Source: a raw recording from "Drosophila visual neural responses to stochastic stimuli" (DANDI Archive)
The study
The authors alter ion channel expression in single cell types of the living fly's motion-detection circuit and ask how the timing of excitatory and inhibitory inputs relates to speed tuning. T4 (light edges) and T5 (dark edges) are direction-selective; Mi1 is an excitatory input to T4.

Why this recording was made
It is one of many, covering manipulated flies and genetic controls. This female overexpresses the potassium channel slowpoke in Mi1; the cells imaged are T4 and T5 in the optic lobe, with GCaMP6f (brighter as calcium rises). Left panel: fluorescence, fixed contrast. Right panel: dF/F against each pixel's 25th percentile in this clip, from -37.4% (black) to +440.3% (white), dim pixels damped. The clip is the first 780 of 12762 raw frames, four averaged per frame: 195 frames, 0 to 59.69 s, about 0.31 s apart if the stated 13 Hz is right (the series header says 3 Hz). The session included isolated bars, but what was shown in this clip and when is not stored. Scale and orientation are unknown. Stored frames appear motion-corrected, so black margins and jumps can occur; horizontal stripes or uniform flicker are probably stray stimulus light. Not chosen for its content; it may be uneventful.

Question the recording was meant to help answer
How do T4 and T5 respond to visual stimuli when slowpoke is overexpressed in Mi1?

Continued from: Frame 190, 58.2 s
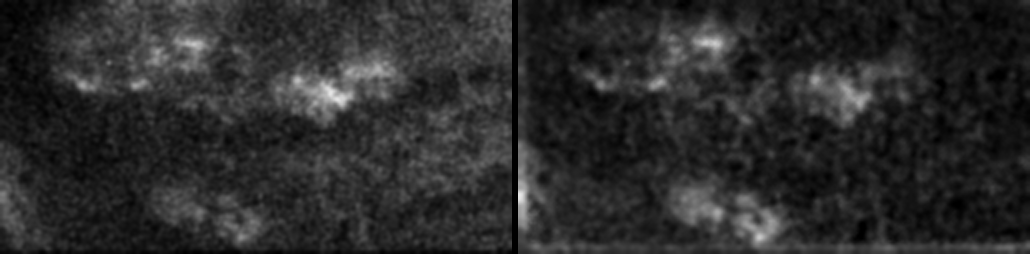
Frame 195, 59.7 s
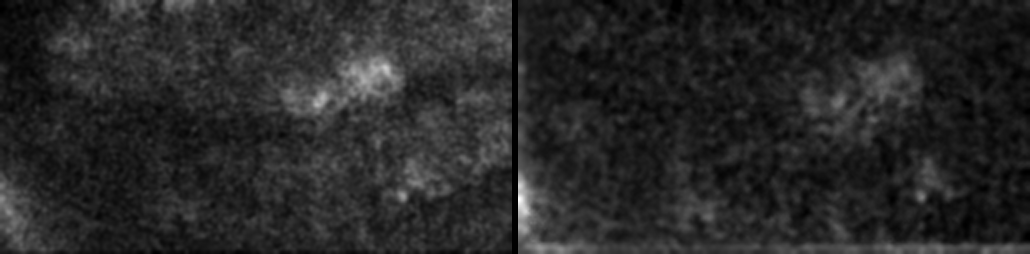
T4 and/or T5 activity passes along the upper band toward the side where the lower edge curves up, then subsides. The string and patch at the opposite end fade from 58.5 s and are nearly gone by 59.1 s. Meanwhile the dense cluster strengthens to about 200% dF/F, and its peak shifts from its nearer part at 58.8 s to the part farther along at 59.1 s. A lower-band patch on that side appears at 58.5 s and fades to a small spot.

This continues the sequence seen up to 58.2 s and fits a stimulus sweeping across retinotopic columns, as near 9 s. The tissue shifts again, so focus may hasten the loss of some early sites. From 59.4 s the cluster's dF/F falls sharply, by about half in its farther part within 0.3 s, but at 59.7 s both parts remain roughly 70 to 90% above baseline. Calcium there has probably not finished clearing when the clip ends, although brighter background light may add a little to this figure. Slowpoke's effect on T4 remains unresolved.

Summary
T4 and T5 compare excitation and inhibition from neighbouring points in visual space, becoming selective for moving light and dark edges respectively. Their columns form a retinotopic map, so a moving edge should recruit neighbouring processes in turn. Here, after a weak start (0.6–2.2 s), GCaMP6f showed quiet periods broken by ordered responses at 8.0–10.8, 11.4–15.4, 24.0–27.4, 32.6–35.7, 45.8–50.5 and 57.2–59.7 s, plus a small local one at 36.6–39.4 s. Near 9, 13, 25 and 58 s activity moved toward the side where the lower tissue edge curves up; at 32.6–35.4 and 45.8–48.3 s the main wave ran the opposite way. The 57–59 s response repeated the sites and order of 8–10 s. Five other flies of this dataset, including two genetic controls, respond at about the same times, so the main waves are probably driven by the stimulus. An even background, similar in dark and bright tissue, rises from 8, 32.6 and 57 s and falls near 25 and 48–50 s, in all six flies at similar times. It is probably stray light, suggesting bright edges (T4) with the rises and dark edges (T5) with the falls.

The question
Partly, and only descriptively. With slowpoke overexpressed in Mi1, the mixed T4/T5 population still gives strong, local, sequential calcium responses and returns close to baseline between them (28.3–32.3 and 52.6–56.6 s), on much the same timetable as the controls. Strong responses accompany the probable bright edges (8–14 and 33–35 s), so T4 output is probably not abolished, but the edge polarity is inferred and T4 was not separated from T5. The movie does not show whether slowpoke changes speed tuning, amplitude or timing: stimulus times are missing, single flies differ in imaging plane and signal, the frame rate is uncertain, and saturation, focus shifts and GCaMP6f decay obscure the kinetics.

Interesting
1. Activity crosses the upper band in opposite directions (12.3–13.5 versus 32.6–35.4 s), and several other flies reverse at similar times. Edges moving both ways probably drove it, perhaps through different preferred-direction subtypes. Yet a set at the dark end advances toward the mid-band at 8, 33 and 57 s whichever way the main wave runs, which could mean another layer or subtype. I am fairly sure of the main reversal and less sure of that set. Aligning responses with edge direction and polarity, and mapping each process's tuning, would test this.

2. Facing patches across the dark gap are active together at 36.6–39.4 s, the lower one starting about 0.3 s earlier and the upper one lasting longer. No matching event appears in the other flies. They could be matching columns in two layers, a T4–T5 pair, or spontaneous activity. My confidence is low, as this is one event. Receptive-field mapping with separate T4 and T5 drivers would tell; overlapping fields would support matching columns.

3. The tissue shifts more from frame to frame during active episodes than in quiet ones. The fly may move when stimulated, and in other work an octopamine agonist alters the temporal tuning of fly motion neurons (PMC4443275). Bright activity could equally mislead the motion correction. Volumetric imaging with a calcium-insensitive red marker, while tracking movement, would separate them.

